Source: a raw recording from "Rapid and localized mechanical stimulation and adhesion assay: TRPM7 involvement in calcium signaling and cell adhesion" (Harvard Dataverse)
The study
The authors vibrate the gel beside human umbilical vein endothelial cells (HUVECs) with a glass probe and follow intracellular calcium. One series varies the gel coating; another compares TRPM7 siRNA with non-targeting siRNA.

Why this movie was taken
It is one of many single-field recordings collected to compare conditions; it was not picked as an example. This is the control coating: 20 kPa polyacrylamide, Sulfo-SANPAH-activated and fully fibronectin-coated, no siRNA, 37 C. Left: DIC. Right: same field, YPet/ECFP ratio of the Cameleon sensor (higher = more calcium), log scale from blue (<=1.5) through cyan, green and yellow to red (>=5). Brightness follows sensor fluorescence; colour in dim areas is unreliable. 40x widefield, about 0.4 µm per pixel (inferred). There are 17 unevenly spaced frames: 0, 30, 60, 90, 120, 201, 207, 217, 227, 237, 247, 257, 267, 297, 327, 357, 387 s. One stimulus is logged between frames 5 and 6; the vibration (about 207 Hz) is not filmed, and the probe position and target cell are not logged. Channels were smoothed, background-subtracted and aligned, without bleach or drift correction.

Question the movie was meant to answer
Does the calcium ratio change after the vibration and, if so, where, when and for how long?

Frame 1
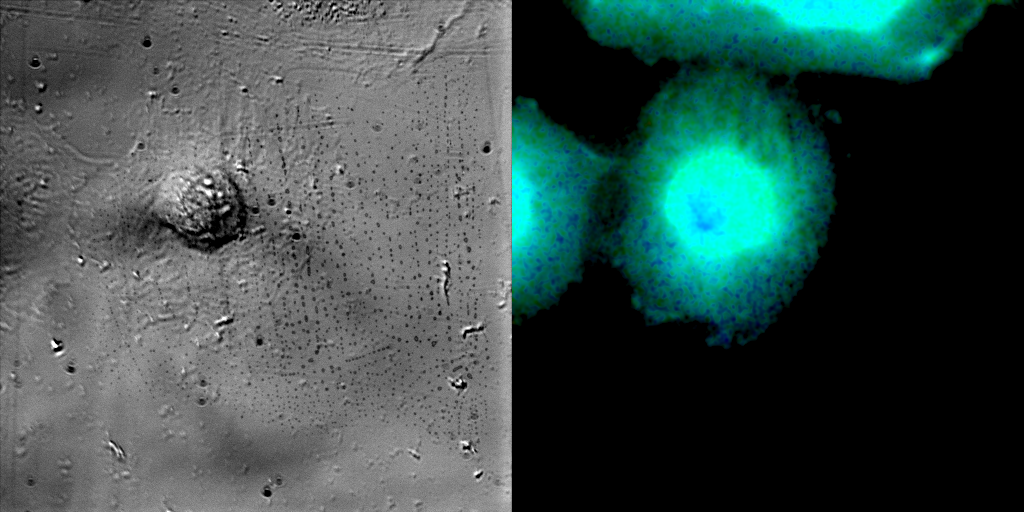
Three human endothelial cells share this field: one whole cell, with parts of two neighbours, one beside it and apparently touching at a narrow contact, the other passing close to its upper margin. Endothelial cells line vessels and sense force. Here they should grip the fibronectin-coated gel through integrins, which couple to actin under tension, so shaking the gel should load adhesions, cytoskeleton and membrane together. From other work, such loading can open mechanosensitive cation channels, with TRPM7 the candidate in this study, and can trigger calcium release from the ER. Pumps in the plasma membrane and ER normally hold cytosolic calcium near 100 nM, so even brief entry or release would stand out. Cameleon reports it: calcium binding raises FRET, and so the YPet/ECFP ratio.

Before stimulation the cells appear to be at rest. The ratio is low, roughly 2, and similar in all three cells, with no wave or local hot spot. The whole cell has a thick, granular, domed body in DIC, surrounded by a thin, widely spread margin; its centre is bright because more sensor lies in the light path, not because calcium is higher. A slightly lower-ratio patch within the body could reflect organelles, the nucleus or optical thickness. One frame cannot show whether this baseline is steady.

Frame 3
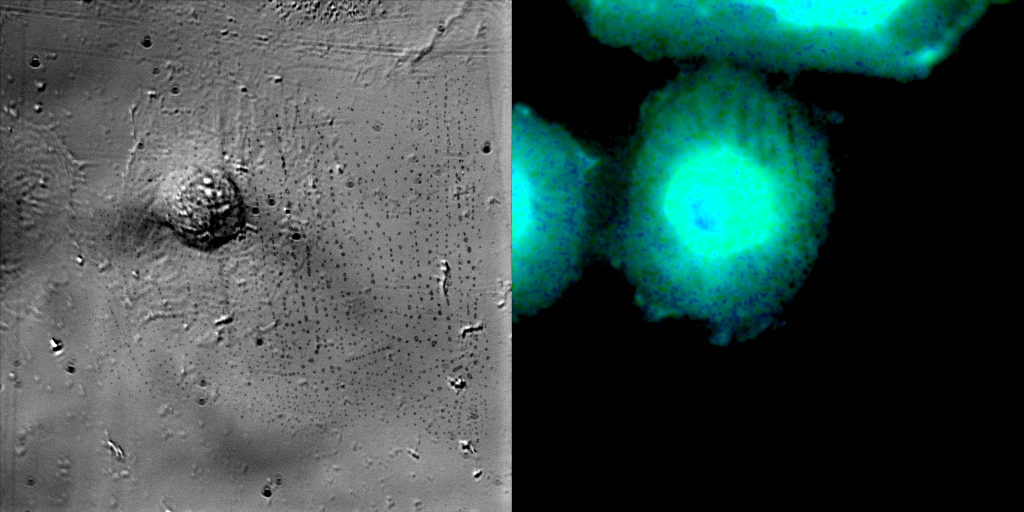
The endothelial cells are keeping their cytosolic calcium low, so resting entry and leak appear to be balanced by pumps and exchangers. Cameleon stays near its starting ratio in all three cells. The lower part of the whole cell's body edges up by about 0.1 at 30 s and partly returns by 60 s, while its low-ratio patch weakens slightly. The upper neighbour's centre flickers in step, so this is probably measurement variation and not a calcium signal. This supports a steady baseline so far, covering about 60 s by the acquisition log rather than the labelled 48 s.

The cell borders are not static. The side neighbour draws its pointed tip back from the whole cell by about 7 µm, most of it in the second 30 s, while the whole cell's facing margin becomes a sharper ridge in DIC. The neighbour is probably releasing weak adhesions under actomyosin tension, and the ridge may be a ruffle. This remodelling precedes the vibration and has no matching calcium rise. Thin contacts could still persist across the dim gap.

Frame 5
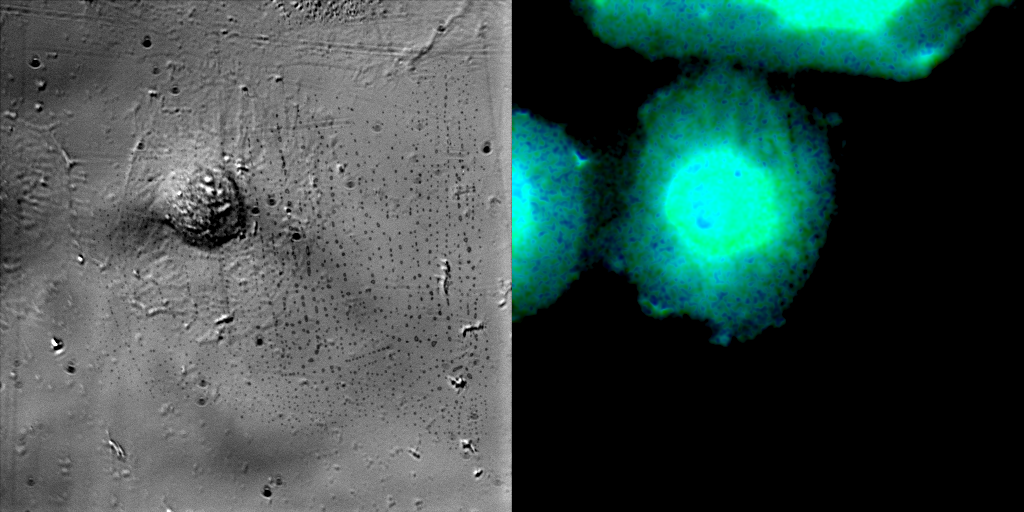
The endothelial cells are still holding calcium at rest, extending the baseline to 120 s by the log, just before the vibration. Cameleon stays near 2 in all three cells. In the last frame the whole cell's body edges up slightly along its lower outer rim, while its low-ratio patch shrinks to a small crescent. Neither exceeds earlier flicker, and neither spreads like a wave. The patch keeps returning in one place, so a fixed structure or optical path is likelier than a local calcium dip.

The side neighbour continues to retract. Its tip withdraws about 3 µm more and condenses into a compact, forked point that also stands out in DIC, probably as actomyosin gathers membrane around a remaining adhesion or thin tether. The whole cell's facing ridge softens at 120 s but stays traceable, so it could be a freed, slightly raised cell edge as well as a ruffle. A small fold thickens at the whole cell's lower margin, although the margin's outline holds its place. Spontaneous edge remodelling is therefore under way without a clear calcium rise, so later edge movement alone would not demonstrate a mechanical response.

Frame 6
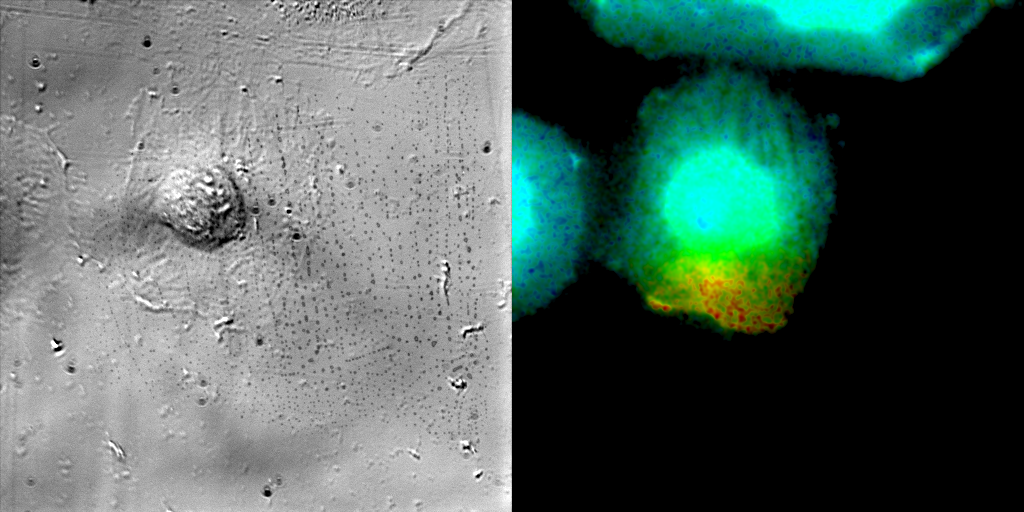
The whole cell now carries a strong but local calcium rise in this first frame after the vibration, at 201 s by the log. Cameleon climbs from about 2 to roughly 3.3-3.8 across the lower margin, peaking near 4, and grades to about 2.4 in the lower body. The upper two-thirds of this cell rises by less than 5%, and neither neighbour rises. Equally dim margins elsewhere do not rise, so weak signal alone cannot explain it.

Calcium most likely enters through channels on this side and diffuses inward against buffers and pumps; a thin margin also concentrates any influx. In earlier HUVEC work with such vibration, chelating external calcium abolished most responses, while emptying ER stores or blocking phospholipase C left mainly local ones (PMC3203865). A local rise therefore fits entry with little ER amplification, although local release or a brief membrane leak is possible. The 81 s gap hides the onset and any wider early rise.

The lower margin also pulls back. A short tongue that held its place through the baseline is gone, leaving the edge there about 5 µm further in, and folds sharpen along the margin. Calcium may drive this through actomyosin and through adhesion disassembly, which needs calcium influx in other cells (PMC7159923), but the moving gel could also have peeled the edge loose. A small fold was already thickening here beforehand.

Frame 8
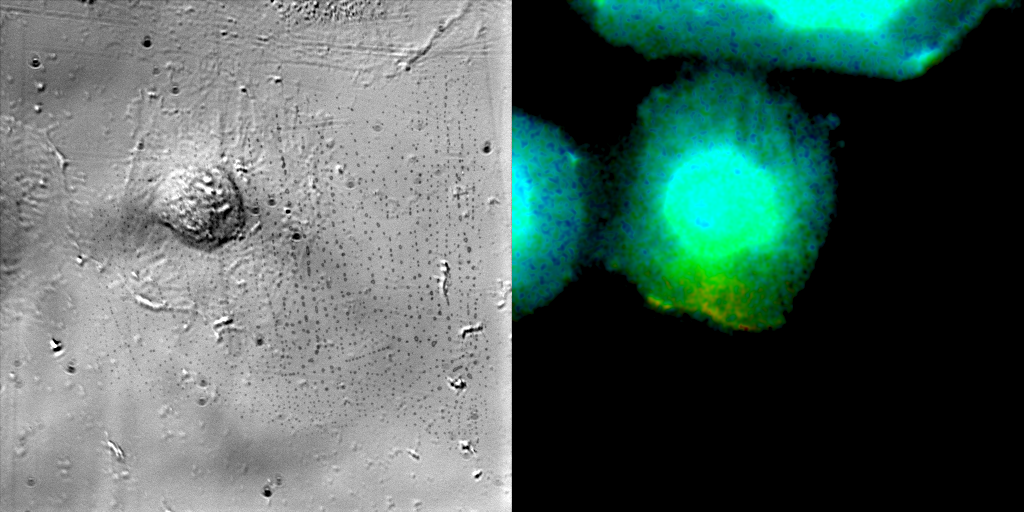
The whole cell is now clearing its local calcium load faster than calcium is supplied, and at first the load also spreads. Over 16 s by the log (201 to 217 s), the mean Cameleon ratio in the lower margin falls from about 3.5 to 3.2 at 207 s and 2.7 at 217 s. At 207 s, while this peak drops, both flanks just above it edge up by about 0.1-0.2 before falling in turn, and the thick body hardly changes. A front that advances only a few micrometres in 6 s while losing height fits buffered diffusion, not a regenerative wave. By 217 s the high zone has shrunk toward the edge, lasting longest in the central lower margin, its rim and the folded corner.

Plasma-membrane pumps and exchangers, ER pumps and diffusion into the larger body probably share this clearance. The persistent rim suggests weak continuing entry there, though fewer ER stores or a noisy ratio in the thin edge could also explain it. Recovery argues against a large unsealed tear, but not a small resealing one.

The neighbours stay near baseline, so no intercellular spread is evident. The DIC folds barely change, so they do not relax as calcium falls.

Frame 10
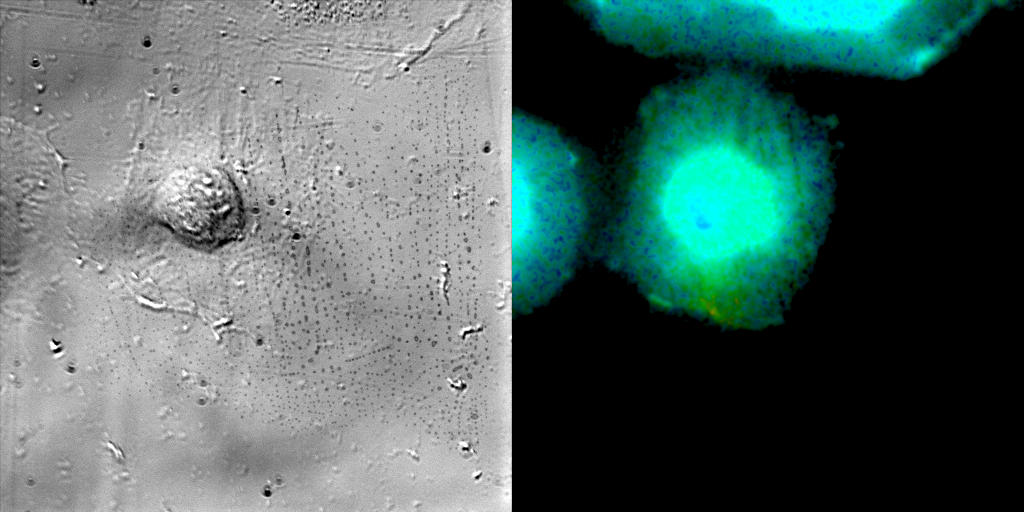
The whole cell is still clearing calcium and is now close to its resting state, with only a small pocket left at the central lower margin. Between 217 and 237 s by the log, Cameleon there falls from about 3-4 to roughly 3. The lower body loses its gradient first, and the folded corner drops to about 2-2.5 by 227 s. That sequence weakens my earlier suggestion of continuing entry at the corner, though slight entry or slower extrusion at the central margin remains possible.

The zone contracts in place without a second rise, so removal by pumps, exchangers and diffusion probably outweighs any remaining supply. The body stays only marginally above baseline, its fixed low-ratio patch is distinct again, and neither neighbour shows a response.

The marginal folds look longer and more continuous in DIC at 237 s, but other cell edges sharpen too, so a focus shift could contribute. If real, this remodelling is outlasting most of the calcium rise.

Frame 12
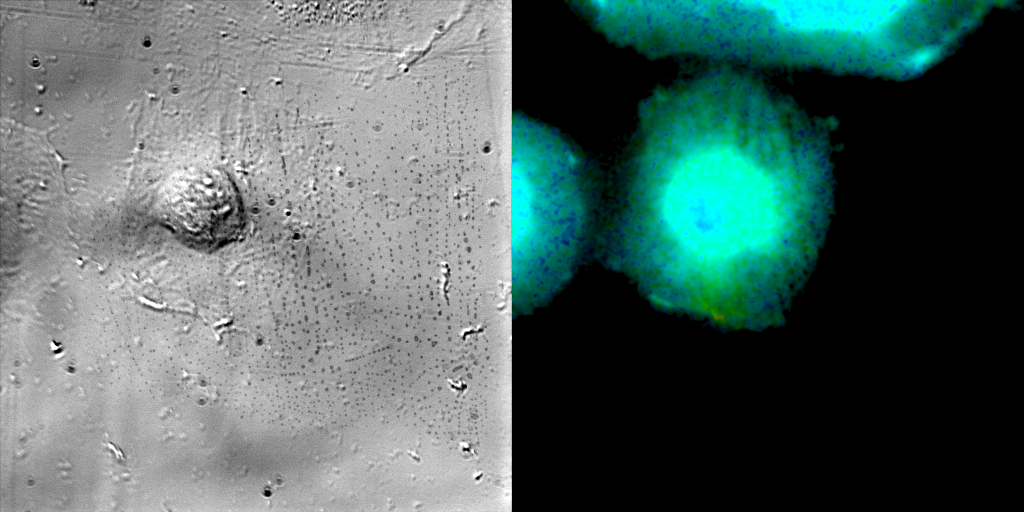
The whole cell has nearly finished clearing the calcium load, but its recovery has slowed. Between 237 and 257 s by the log, Cameleon in the lower-margin pocket eases only slightly, from about 3 to roughly 2.5-3, compared with the steep fall soon after stimulation. What remains is a faint zone below the body and a tiny rim focus near 3-3.5. That focus dims at 247 s and stands out again at 257 s, a change within edge noise and not a second release.

Pumps and exchangers probably work more slowly as calcium approaches rest, while buffers give back bound ions. Slight residual entry at the rim or slow sensor unbinding could also sustain this tail, and the ratio cannot separate them.

The neighbours dip marginally at 247 s and partly return, so they still show no response. The lower-margin folds persist almost unchanged in DIC; whatever holds them no longer seems to need high local calcium.

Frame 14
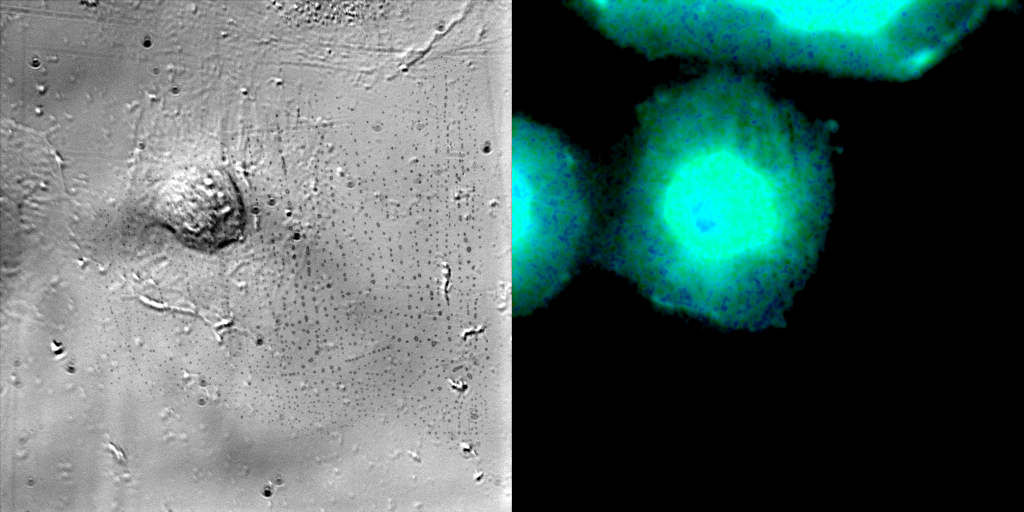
The whole cell has now brought calcium back to rest throughout, and the local response is over. By the log, the lower-margin pocket still holds at about 2.4-2.8 at 267 s, with its rim focus fading. By 297 s both are gone and Cameleon there reads about 2.05, matching its level before the vibration, so the last excess clears 66-96 s after the first post-stimulus frame. The true duration is longer by the unseen onset.

The slow tail and its later full loss do not follow one exponential decline: the early fall, continued, would leave less at 257-267 s and slightly more at 297 s. That could mean that a small residual entry stopped, by channel closure or membrane resealing, leaving pumps to finish. The ratio is not linear in calcium and the 30 s gap hides the last step, so a gradual decline is not excluded. Either way, this argues against a lasting leak.

The body and neighbours show no separate response. In DIC the lower-margin fold lengthens into a more continuous ridge, so edge remodelling continues at resting calcium.

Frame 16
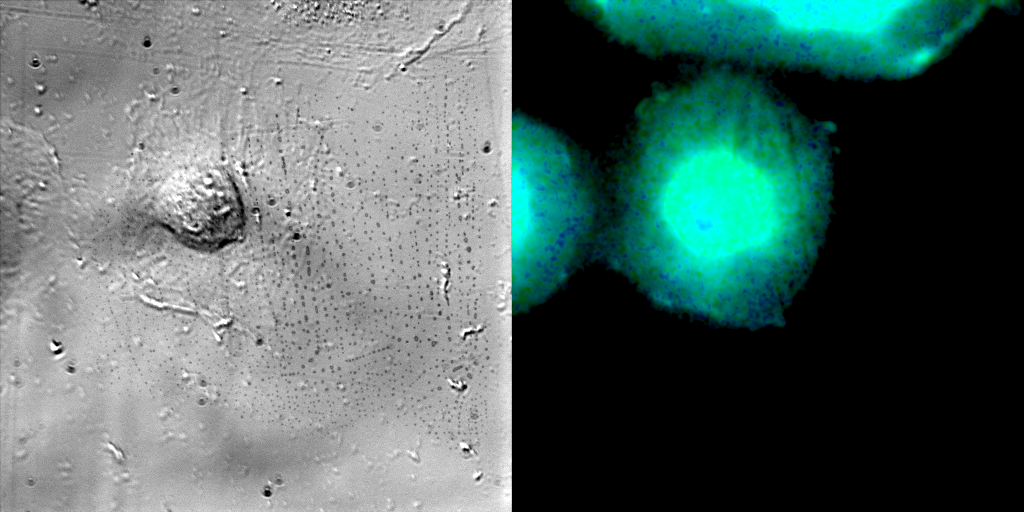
The whole cell is holding calcium at rest, now for about 60 s by the log (297 to 357 s) since its last local excess cleared. The lower margin that responded stays near 2.06 in Cameleon ratio and shows no second rise, so its plasma membrane is probably intact enough, and its pumps active enough, to balance resting entry. At 357 s the whole cell's body reads about 0.05 higher and its fixed low-ratio patch shrinks again; a change this small lies within frame-to-frame variation and is not a new signal.

The side neighbour is changing shape without a calcium rise. Its forked tip continues to shrink back and flatten, while the broad margin below it pushes about 2 µm toward the whole cell, so the dim gap between them narrows there. It is probably withdrawing from its old contact point and spreading new lamella beside it, as a motile endothelial cell would. In DIC the whole cell's lower-margin fold thins slightly, which may be relaxation, although focus could contribute.

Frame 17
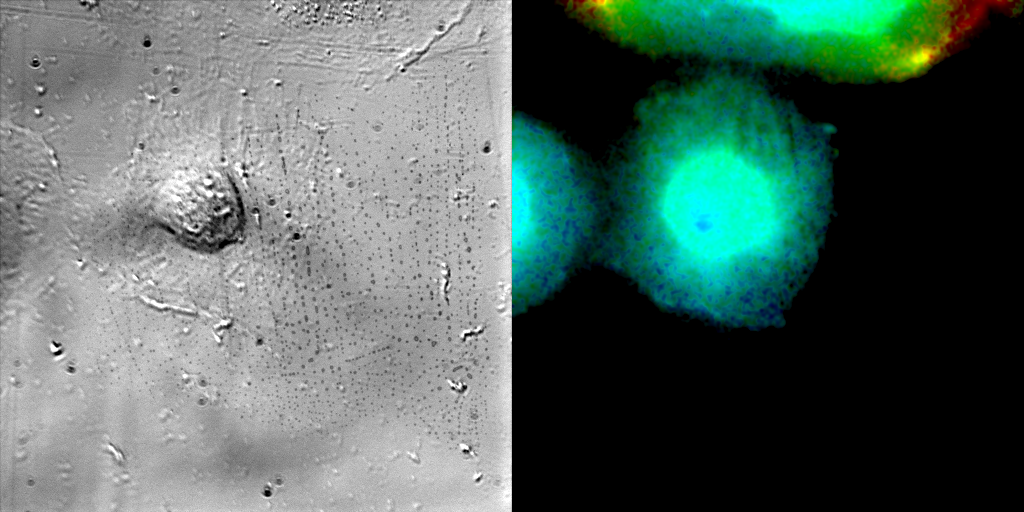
The upper neighbour has started a large calcium rise of its own, in the last 30 s of the log (357 to 387 s). Cameleon reaches nearly 4 at one visible end of its margin and about 5, the top of the scale, at the other. Between them it falls through 3 to about 2.2-2.3 nearest the whole cell, and the thick centre stays near 2.1. Both high zones run to the edge of the field and most of this cell lies outside it. Calcium may be entering or being released at the periphery, or a wave may be arriving around the thick body from the unseen part. The whole cell and the side neighbour stay essentially at rest, so bleaching drift cannot explain it. The whole cell's facing margin gains less than 0.1, which could be stray light from this neighbour.

The vibration ended at least 186 s earlier, and the margin nearest the whole cell rises least, which argues against direct spread from that cell. Spontaneous calcium activity seems likeliest; a delayed mechanical response, a diffusible signal such as ATP, or an unlogged disturbance remain possible. "No response" in this neighbour therefore holds only to 357 s.

The side neighbour's broad margin spreads slightly further toward the whole cell. Recording stops here, leaving peak, spread and recovery of the rise unknown. Only the whole cell's earlier local transient is closely timed to the stimulus.

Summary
Endothelial cells hold cytosolic calcium low by balancing leak against pumps and exchangers. Force carried through integrins, actin and membrane can upset that balance through channels or ER release. By the acquisition log, all three cells rested at a Cameleon ratio near 2 from 0 to 120 s, while the side neighbour retracted its tip by about 10 µm. At 201 s, the first frame after vibration, the whole cell had a local rise to about 3.3-3.8 at its lower margin, peaking near 4 and fading into the body, and the margin's central tongue had drawn in by about 5 µm. At 207 s the rise had spread slightly along both flanks while its peak fell, as diffusion would. The central pocket dropped to about 2.6 by 237 s, lingered near 2.5 until 267 s and was at baseline by 297 s. Pumps, exchangers and diffusion probably cleared it, perhaps against slight residual supply. Rest then lasted to 387 s, which argues against a lasting leak. Folds at this margin outlasted the calcium. Between 357 and 387 s the upper neighbour rose to about 4-5 at both visible ends of its margin, while the other two cells stayed at rest.

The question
Yes for one cell of three, with limits. The ratio rises after the vibration at the whole cell's lower margin and is highest at 201 s. It remains detectable to 267 s and is absent at 297 s, so it lasted at least 66 s. The far third of the cell changed by about 2% against about 54% in the near third, a local response by the criterion used in earlier HUVEC work, where 20% of control cells responded locally and 80% globally (PMC3203865). The 81 s gap hides latency, true peak and any earlier spread, although imaging is reported to resume at once after the vibration.

The probe position is not logged. In four of five other recordings from this deposit the rise in the first frame after vibration sits on the same side of the field, which suggests that the probe usually worked there and strengthens the link to the stimulus. The fifth showed no such rise, but had a brief one at its opposite end about 105 s later, gone in the next frame. With the upper neighbour's rise here, that shows that large events can also occur without a fresh stimulus. Vibration is therefore the probable cause of the first response, not a proven one. This movie cannot identify TRPM7 or any other source.

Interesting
1. The upper neighbour's late rise is high at both visible ends of its margin and nearly absent close to the whole cell. This could be a spontaneous peripheral event, a wave arriving from the part of the cell outside the field, or a delayed response. I am confident of the rise, but not of its cause. Longer, wider recordings with sham vibration, and apyrase to remove extracellular ATP, would help separate these.

2. The whole cell's lower margin holds its outline for 120 s and then loses about 5 µm at its centre during the gap that contains the vibration; its folds persist after calcium returns to rest. Calcium may have started contraction or adhesion release that Rho kinase then sustained, or the moving gel may have detached the edge. A small fold had begun to thicken beforehand. I am confident of the retraction and unsure of its cause. Actin imaging with BAPTA loading or Rho-kinase inhibition would test it.

3. The calcium rise stays local, declines fast, then slowly, then disappears. In earlier HUVEC work, emptying ER stores or blocking phospholipase C left mainly local responses (PMC3203865), so this cell may show entry with little ER amplification. The late tail could be residual entry that ends by channel closure or membrane resealing, or simply buffered clearance. I have moderate confidence in entry and low confidence about the tail. Faster imaging with calcium-free medium, ER-store depletion and a membrane-impermeant dye would help.

